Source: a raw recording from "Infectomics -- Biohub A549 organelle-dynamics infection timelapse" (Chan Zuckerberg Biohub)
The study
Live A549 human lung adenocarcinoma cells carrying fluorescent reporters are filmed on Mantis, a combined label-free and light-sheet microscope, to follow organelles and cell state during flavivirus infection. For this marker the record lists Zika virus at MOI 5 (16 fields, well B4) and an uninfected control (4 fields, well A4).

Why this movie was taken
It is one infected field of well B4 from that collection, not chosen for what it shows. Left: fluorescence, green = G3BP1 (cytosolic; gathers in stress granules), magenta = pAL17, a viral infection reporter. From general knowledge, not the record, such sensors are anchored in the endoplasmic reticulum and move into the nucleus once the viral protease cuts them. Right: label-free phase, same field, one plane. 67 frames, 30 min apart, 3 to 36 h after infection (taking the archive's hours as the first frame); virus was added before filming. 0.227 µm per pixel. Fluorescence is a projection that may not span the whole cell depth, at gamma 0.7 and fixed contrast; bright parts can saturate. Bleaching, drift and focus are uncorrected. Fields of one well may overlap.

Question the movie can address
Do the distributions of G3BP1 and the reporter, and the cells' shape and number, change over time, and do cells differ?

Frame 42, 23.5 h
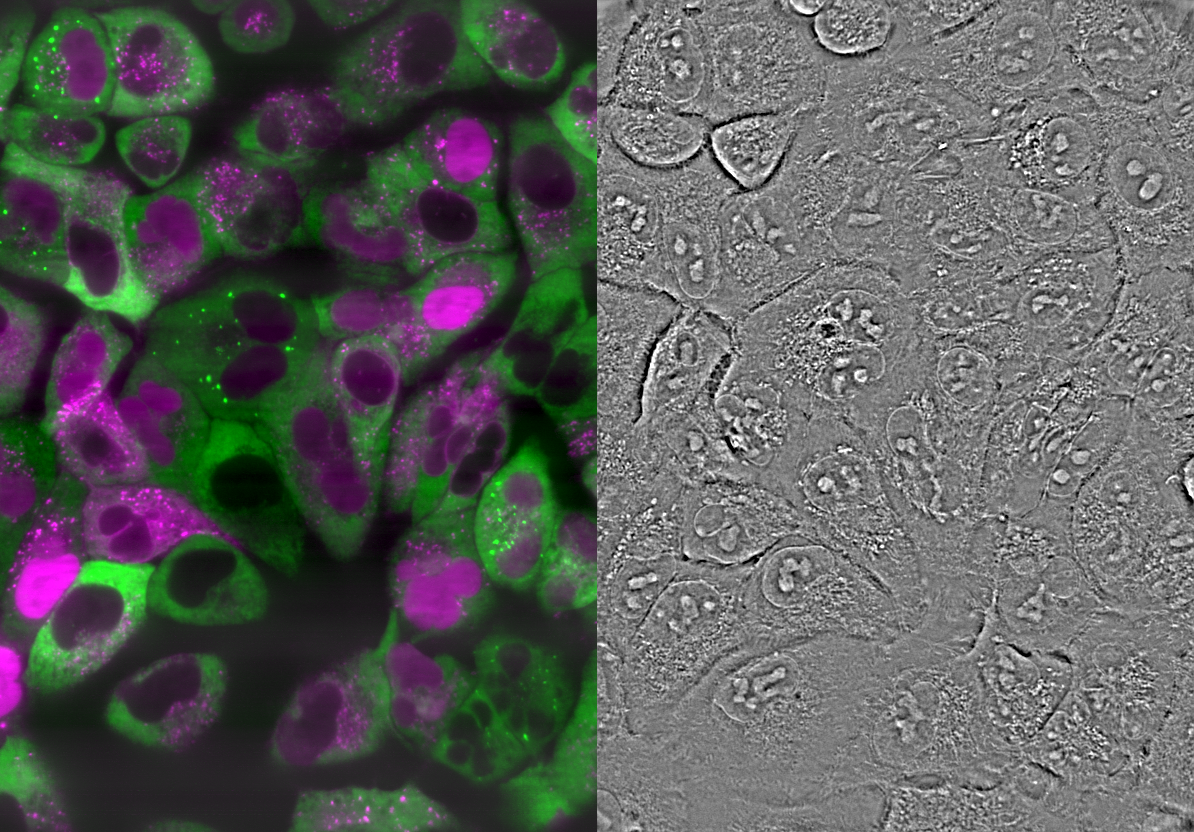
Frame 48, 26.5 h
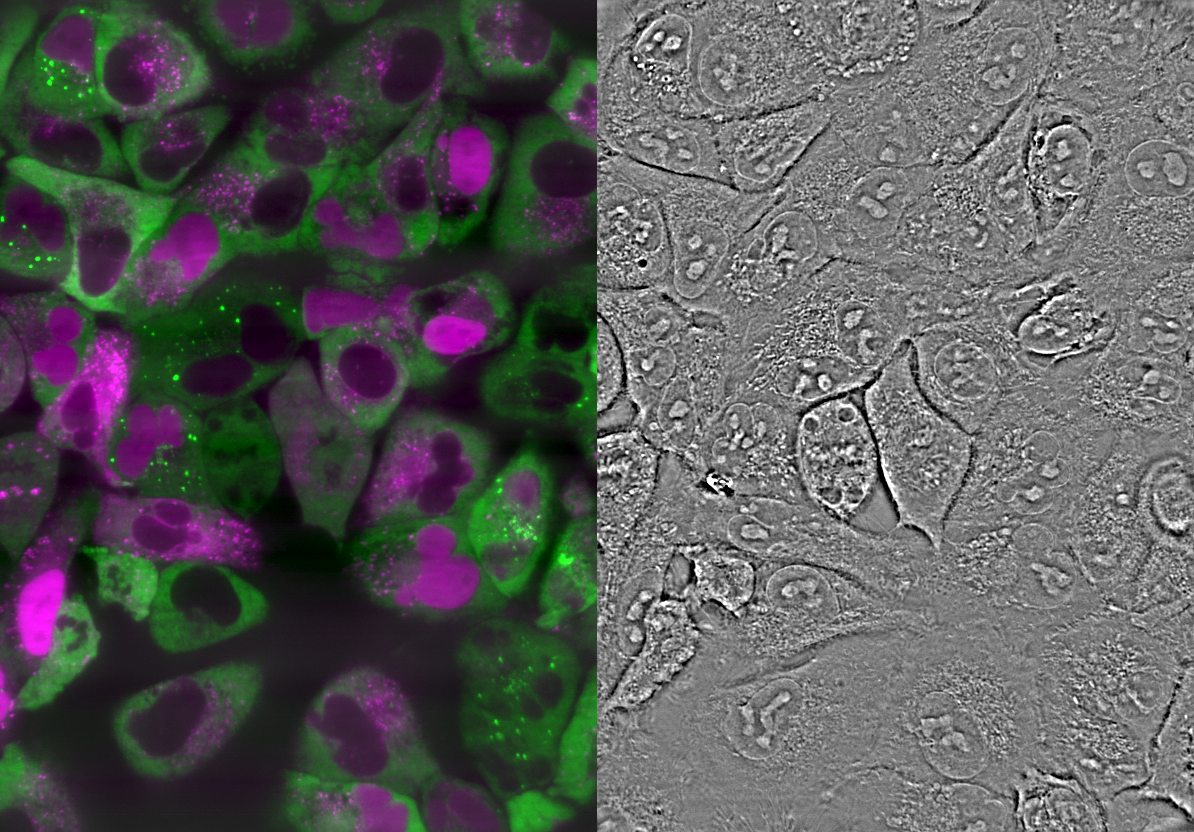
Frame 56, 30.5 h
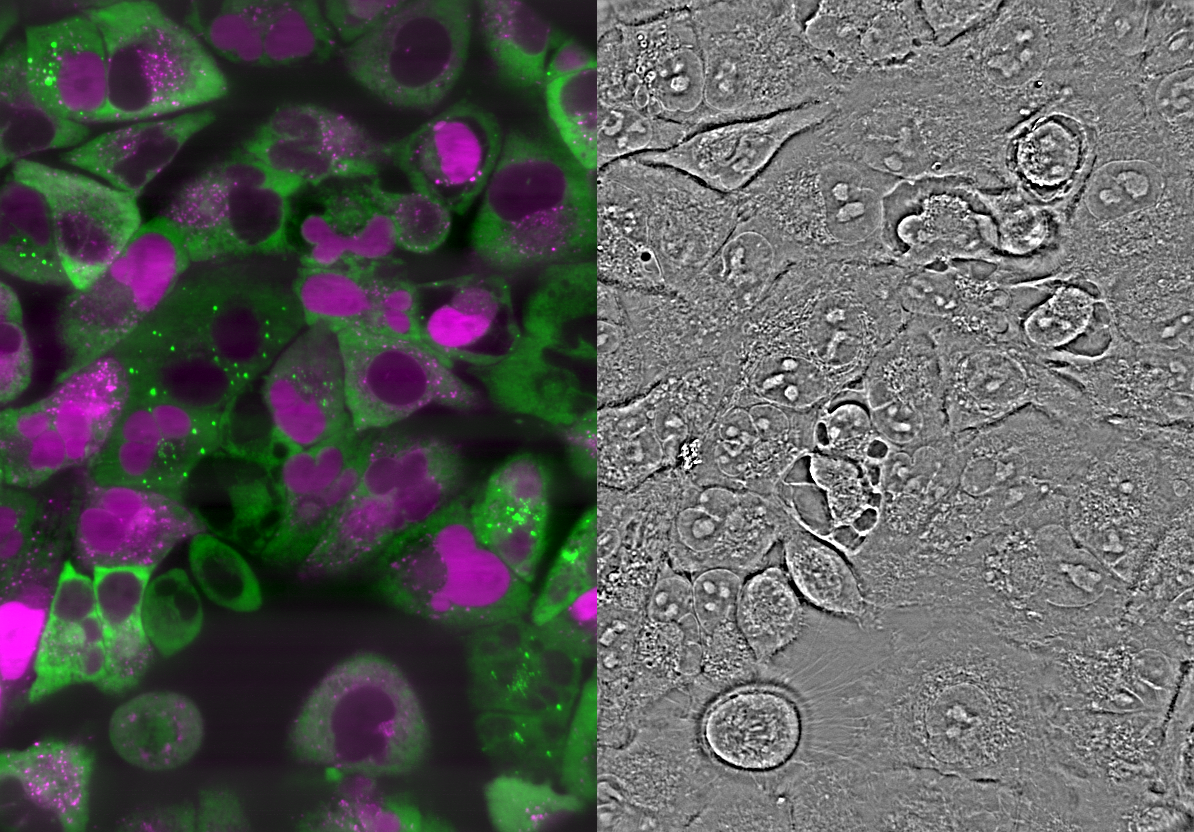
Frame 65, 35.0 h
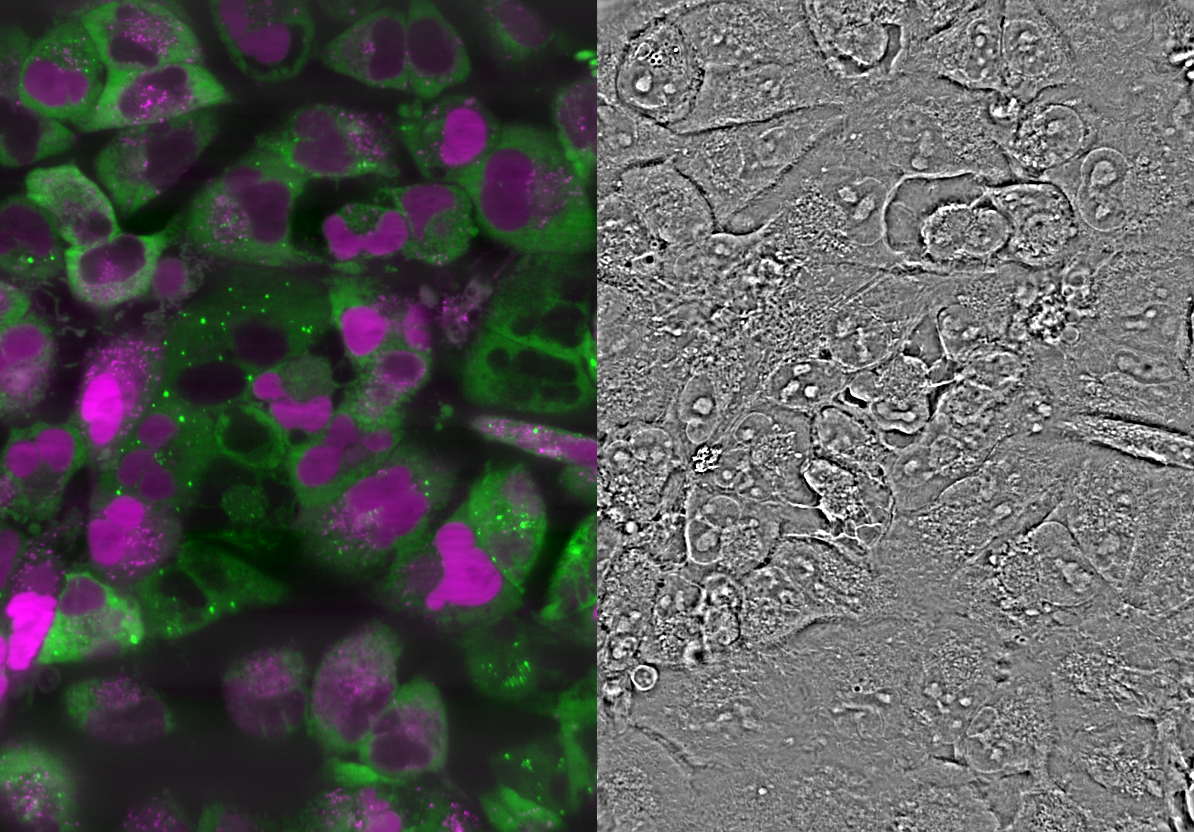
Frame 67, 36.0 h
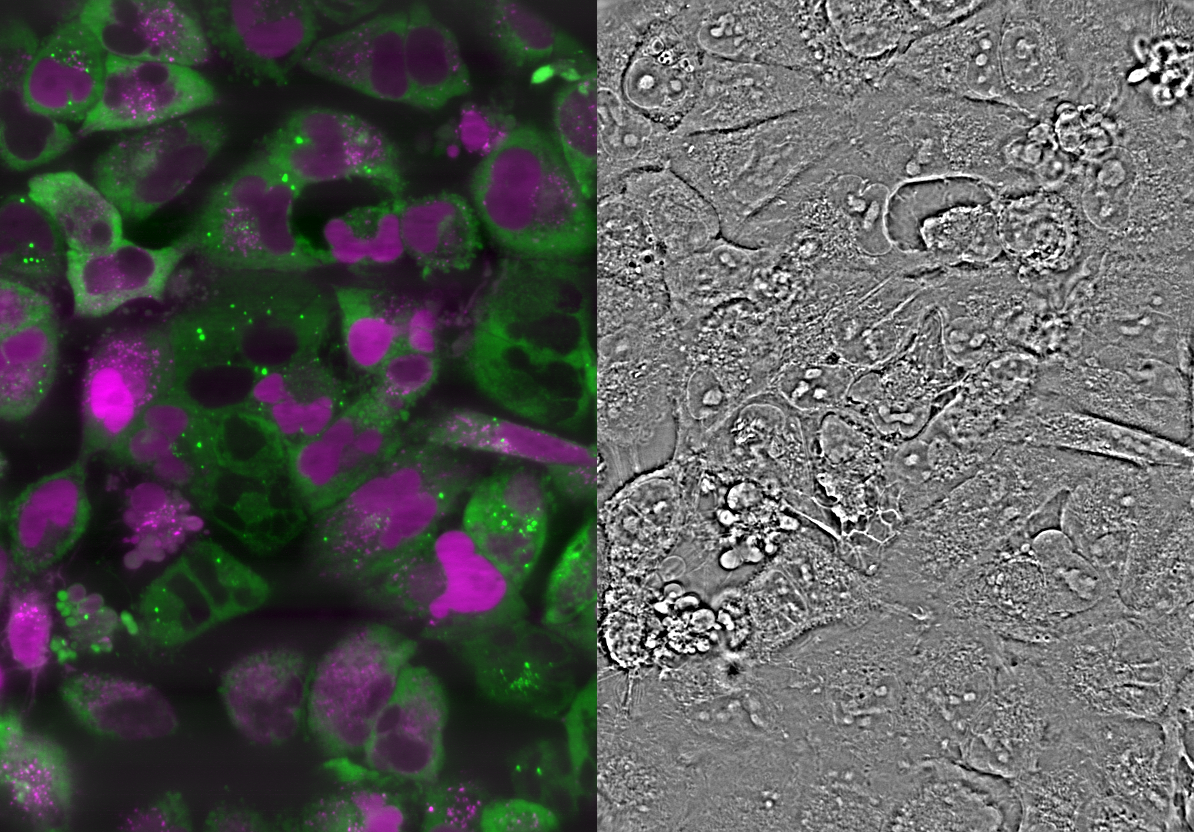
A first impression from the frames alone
Reporter-filled nuclei bend around a smooth, rounded juxtanuclear domain that persists for hours. From about 24.5 h, and clearly by 28-29 h, at least two reporter-filled nuclei are indented by a rounded zone that holds little G3BP1 and a smooth intermediate reporter level. It lies on the concave side of the nucleus and stays in place as the cell shifts. It is neither empty like the vacuoles nor punctate like the earlier reporter clusters. Zika is known from other work to gather ER membranes and cytoskeleton into a juxtanuclear replication region. I infer that this may be such a factory, made visible by uncut ER reporter and G3BP1 exclusion. One of these cells dies at about 34 h and another is intact at 36 h, so the domain alone does not set the time of death. The notes describe cavities and lobing but not this domain. Lobed nuclei also occur in controls, so the domain matters more than the nuclear shape.

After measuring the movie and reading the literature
Infected nuclei bend around a smooth juxtanuclear domain
Late in Zika infection about a quarter of cells whose nuclei have filled with the infection reporter show a smooth, rounded zone against the nucleus, probably the already described perinuclear viral replication compartment, though a few uninfected cells show a similar zone.

What cannot be tested comes first: there is no ER, Golgi or viral label, so the identity of the domain is inferred, and the control comparison went partly against the first reader.

The domain itself is real. In the lower-right cell the nucleus is concave from about frame 47, and cytoplasm facing the dent goes from about 0.75 to 0.48 to about 0.28 of brighter cytosol in G3BP1. Its reporter is a third of the nuclear level and above that on another side of the nucleus. A nuclear lobe would hold less G3BP1; a vacuole would be black. Phase shows a rounded granular area there. The upper-left cell is similar and dies near 34 h. The U-shaped nucleus encloses a zone that is not poor in G3BP1.

It recurs in all three other infected movies, from one well. At frame 54 I scored a clear zone beside 17 of 63 detected reporter-filled nuclei, with about 8 unclear, once and unblinded. Most filled nuclei lack it.

Controls had no filled nucleus with a zone in 26 detections. Yet many control nuclei are dented, and the dents hold reporter-rich, G3BP1-poor cytoplasm; at least two control cells hold a fairly smooth rounded zone, one of them over 11 h. G3BP1 ratio was 0.58 infected and 0.44 control, and contrast did not differ after correcting regions. Radius and roundness did not differ either. Infected zones were smoother (G3BP1 CV 0.16 against 0.27) with slightly sharper edges, in hand-picked regions. Weaker reporter signal and projection through depth could contribute to smoothness.

The most likely reading, about 75%, is a Zika replication compartment maturing within the cell's normal juxtanuclear organelle region. Published work describes the picture: one ER-derived compartment beside a concave bean-shaped nucleus in most infected SNB19 cells at 24 h (PMC8699624), converging ER clusters in living cells (PMC10754076), and one-sided replication clusters in A549 (PMC13288479). The lower frequency here counts somewhat against it. An ordinary Golgi/ER region, about 20%, remains open. The record has no paper.

Little is left as new. Sensor filling preceded the smooth zone in 7 of 12 cells followed by eye, was unclear in 4 and unsupported in 1. These cells were selected for the zone and sampled coarsely. Blinded scoring with ER, Golgi and dsRNA labels in infected and control cells would settle identity.

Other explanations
1) Ordinary Golgi/centrosome/ER region beside a dented nucleus, made to look new because cleavage removes bright puncta (20%). For: G3BP1-poor control concavities, the two smooth control zones, radius and roundness not different (p=0.09, 0.14). Against: infected zones are smoother (G3BP1 CV 0.16 vs 0.27, p=0.0001; reporter CV 0.16 vs 0.22, p=0.003) with slightly sharper edges (1.53 vs 1.82 um, p=0.03). Regions were hand-picked and unblinded, and control reporter is brighter (0.213 vs 0.129), so p-values are descriptive and smoothness may partly follow reporter loss. 2) Vimentin-caged aggresome: overlaps with the best explanation, as Zika vesicles in A549 are reported as aggresome-like. 3) Out-of-focus nuclear lobe or glare (3%): zone has far more G3BP1 than nucleus and a reporter plateau. 4) Vacuole (<1%): vacuoles are black in both channels.

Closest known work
PMC8699624 (opened), nearest: Zika packs ER into one compartment beside the nucleus in 79% of infected SNB19 cells at 24 h (toroidal 60%, spherical 19%), and the nucleus is 'typically distorted into a concave bean-like shape adjacent to the viroplasm'. Same place, time and nuclear dent; differs in cell line, ER and viral stains, no protease sensor or G3BP1. Left as new: only the order of sensor filling and zone smoothing in living A549 cells.
PMC10754076 (opened): live super-resolution of ER clusters converging into perinuclear main replication compartments (50-300 um2); no nuclear dent or G3BP1 in the passages I read.
PMC13288479 (opened): Zika and West Nile replication vesicles cluster on one side of the nucleus in A549, aggresome-like, delaying death.
PMC7708840 (opened): crescent of dense ER with dsRNA in U87.
PMC13517270 (opened): NS3 alone makes a spherical compartment at the nucleus.
PMC9640912 (opened): live dengue reporter; nuclear signal correlates with perinuclear ER rise.
PMC6613768 (opened): says G3BP1 is in Zika replication complexes in Huh7, against reading low G3BP1 as a factory signature.
PMC12336820 (opened): protease reporter; no match in the passages.

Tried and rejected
Automated segmentation with sector-wise G3BP1: found no consistent infected/control difference, but overlays show background taken as nuclei and filled nuclei missed, so this null is not evidence either way. Tracking of the upper-left cell jumped between objects; not used. Hand regions include two or three control circles touching a nucleus, lowering control ratios; a check moved or dropped these and the contrast then did not differ. Rejected: that G3BP1 exclusion marks infection, and that the smooth zone is absent from controls. Display: values were linearised from gamma 0.7 and zone levels are far from saturation; the projection may overlay structures at other depths, so size, depth and 'smoothness' could be partly projection, and no z-stack was available. Frames were single, not averaged.

